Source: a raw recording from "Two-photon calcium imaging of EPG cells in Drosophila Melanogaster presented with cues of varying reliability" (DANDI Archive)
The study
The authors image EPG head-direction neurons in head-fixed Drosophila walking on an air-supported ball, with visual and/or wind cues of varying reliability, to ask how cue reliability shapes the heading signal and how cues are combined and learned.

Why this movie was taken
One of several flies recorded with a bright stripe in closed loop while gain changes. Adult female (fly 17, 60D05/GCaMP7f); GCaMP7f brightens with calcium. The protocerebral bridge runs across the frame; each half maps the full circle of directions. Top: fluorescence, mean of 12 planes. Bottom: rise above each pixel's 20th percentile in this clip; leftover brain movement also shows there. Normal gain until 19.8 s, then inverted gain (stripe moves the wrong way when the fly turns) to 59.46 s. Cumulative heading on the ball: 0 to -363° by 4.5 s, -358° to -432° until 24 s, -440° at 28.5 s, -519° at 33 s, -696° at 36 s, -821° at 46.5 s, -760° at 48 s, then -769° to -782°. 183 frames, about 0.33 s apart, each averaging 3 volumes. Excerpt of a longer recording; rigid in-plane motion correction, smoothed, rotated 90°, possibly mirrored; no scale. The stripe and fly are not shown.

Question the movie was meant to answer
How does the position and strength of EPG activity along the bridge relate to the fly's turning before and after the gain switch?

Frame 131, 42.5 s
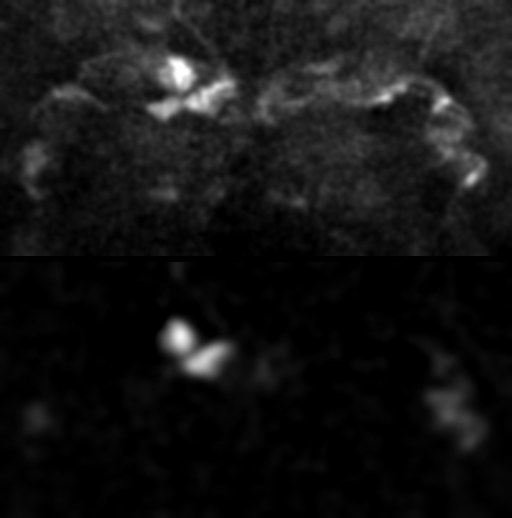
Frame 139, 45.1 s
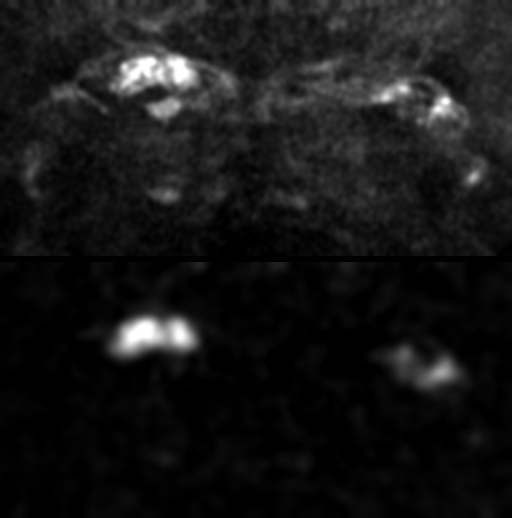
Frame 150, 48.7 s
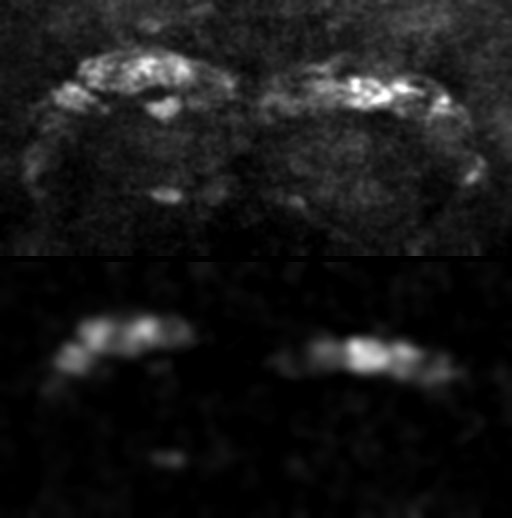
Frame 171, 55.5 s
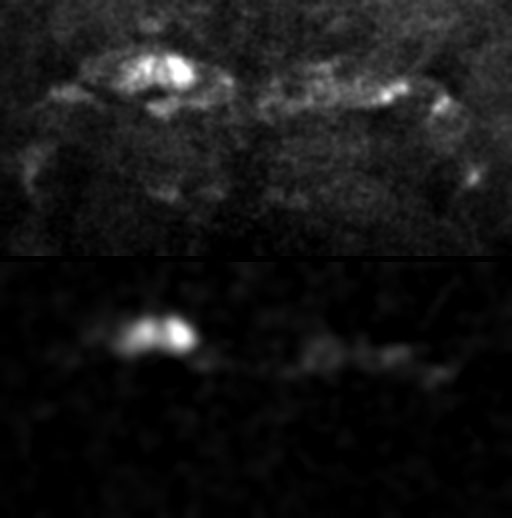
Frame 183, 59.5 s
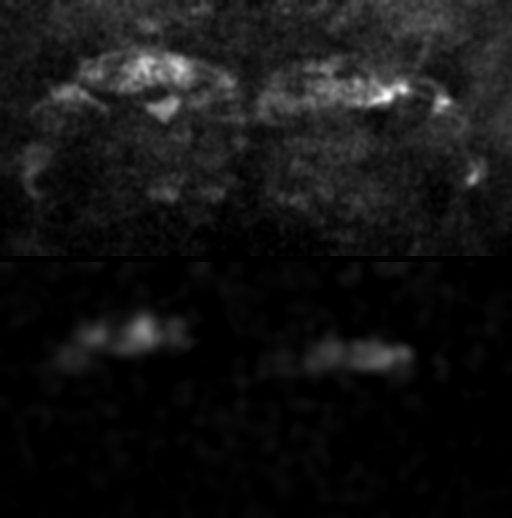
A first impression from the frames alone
A weak bump is narrow soon after the switch but broad and drifting after prolonged inversion. Seen: at 22.5-23.5 s the fly is nearly still and the bump is faint but keeps a compact peak at one glomerulus, with modest neighbours. At 51-54 s heading is again constant and the bump is faint, but activity spreads over several glomeruli and its centre drifts about 60 degrees. The broad shape returns at 59.5 s. Low amplitude alone therefore does not explain the breadth. Established: ring-neuron inputs onto EPG neurons are plastic. Inference: half a minute of stripe motion inconsistent with self-motion may have smeared the visual inhibition at each heading, so a stationary stripe no longer pins the bump. The earlier notes blamed low walking drive, which by itself predicts the narrow case as well. There are few rest periods, and bridge position differs between them.

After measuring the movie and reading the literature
Fly compass blurs as it leaves the landmark
In one episode in one fly, the compass signal followed a stripe moving the wrong way for 26 seconds, then broke away from it, became broad and slid further off while the fly was not turning; in other flies, losing the stripe did not reliably broaden the signal.

The first reader saw that this fly's weak compass bump is compact soon after the stripe's motion was inverted, but broad and moving half a minute later. In this one pair of bouts that is correct. At equal amplitude (0.54 v 0.53), concentration falls from 0.65 to 0.39 and drift goes from +2 to -55 degrees while heading is constant. Rescaling the early profile and adding noise gives a median of about 0.6, not 0.39. Focus, shift and saturation do not explain it.

The proposed cause is not supported. With the offset fixed before the switch, the stripe position inferred from heading predicts the bump through 20-46 s of inverted gain to a median 12 degrees; self-motion is off by 95. Width shows no downward trend in that time. Then, within a few seconds, the bump broadens and comes off the stripe: as the fly turns back 61 degrees, the bump moves opposite to the stripe, and while the fly is not turning it drifts on to about 150-160 degrees away. So the reader's phrase that the stripe no longer pins the bump fits; gradual smearing over half a minute is not seen, though hidden gradual change with a threshold remains possible. Breadth first appears at 45.7 s, slightly before the error grows, so order of cause is open.

The wider claim failed its test. Of eight losses of lock found by one rule in six movies, the bump broadened in four, was unchanged in two and narrowed in two; outside this fly, three of seven. Correlations of width with local stripe error have the same sign in all six flies but are mostly weak, and a global error measure shows nothing. Broad bumps also occur in slow flies under normal gain, in three of five others and in this fly after a fast turn, which meets part of the reader's own refuting condition.

Could the processing have made it? Each frame averages three volumes, about 0.33 s. Bump steps late are a median 8.6 degrees per frame, at most 22.5, too small between frames to create a width change of tens of degrees, but faster jitter within a frame or within the calcium response cannot be excluded; one model predicts just that. The 20th-percentile baseline of the display was varied without reversing the result. The excerpt hides the rest of the block, where matched bouts may exist, and stripe position and forward walking are absent.

The source paper links broad bumps with weak cues and remapping and calls early inverted-gain dynamics unpredictable in some flies; mouse work links network gain to realignment. What is left is one well-measured episode. Three earlier fly papers could not be opened.

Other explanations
1. Gradual smearing of visual inhibition (first reader). For: breadth appears late; ring-to-EPG plasticity is established. Against: median R in 4-s windows from 20 s is 0.62, 0.70, 0.68, 0.56, 0.68, 0.73, 0.71, with no downward trend, and the stripe holds the bump to 46 s. The paper says bump profile takes minutes to restabilise. A threshold effect of hidden gradual change is not excluded. About 0.2.
2. Low drive or behavioural state. For: R and amplitude correlate within flies (0.39 here, 0.27-0.79 elsewhere); forward walking unknown. Against: amplitude-matched frames and noise simulation. About 0.15.
3. Calcium trail after a fast turn. For: the trail after the 210 deg turn gives R 0.29-0.40 at 4.5-5.5 s. Against: late breadth lasts about 6 s with heading nearly constant and enters new glomeruli. About 0.05 for the late bout.
4. Glomerulus-dependent shape. For: positions differ (278 v 165 deg); no still bout at the late position exists earlier. Against: per-bin scaling keeps the result. About 0.15.
5. Coincidence: broadening and loss of lock unrelated. For: 4 of 8 events across flies. About 0.3, overlapping 2 and 4.
6. Focus or brain motion. Against; a brief movement at 46.7 s may disturb one or two frames. Under 0.05.

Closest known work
Nearest: PMC12321575 (opened), same dataset. Same: wider bumps go with weaker cues, lower accuracy and easier remapping, across flies and conditions. Left as new: one episode, within one fly, where breadth and loss of the stripe occur within about 2 s and persist while it is not turning.
PMC10060160 (opened, passages): mouse head-direction cells; network gain varies under cue conflict and predicts realignment and drift. Differs in animal and in gain rather than width.
PMC13450861 (opened, passages): model in which uncertain or conflicting cues give more bump motion and a broader time-averaged bump. It predicts the pairing seen here, and says averaging could create the breadth.
PMC9729112 (opened, passages): dopamine tied to turning sets the plasticity rate; no width result in passages read.
PMC12724720 (opened, passages): octopamine in the same plasticity; no width result in passages searched.
PMC8115876, PMC7753972, PMC4704792: tried, not available, so earlier reports of broad or drifting bumps are not excluded.

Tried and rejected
- Von Mises fits per frame were unstable for broad frames; R and FWHM of mean profiles used instead.
- Global stripe error v R in other flies: Spearman -0.14 to +0.11, no relation.
- Local stripe error v R, amplitude removed: -0.47 here; -0.38, -0.20, -0.26, -0.23, -0.04 elsewhere; no significance claimed. Lock strength v R: mixed (+0.62 here; -0.27, +0.45, +0.16, -0.11, +0.29).
- Loss-of-lock events: R 0.74->0.55 (fly 17); fly 28 0.47->0.47, 0.42->0.42, 0.50->0.57; fly 26 0.76->0.69; fly 19 0.49->0.54; fly 29 0.72->0.63; fly 27 0.64->0.38. Fly 29's and fly 17's turning was matched before/after; others' was not.
- Two bumps, one still at the stripe: no peak there.
- Inversion itself as driver: median R lower in inverted gain in 5 of 6 flies, by 0.02-0.13, confounded by movement and by order of blocks.
- My earlier statement that R falls in the same seconds as the turn was too tight: it first falls just before it.

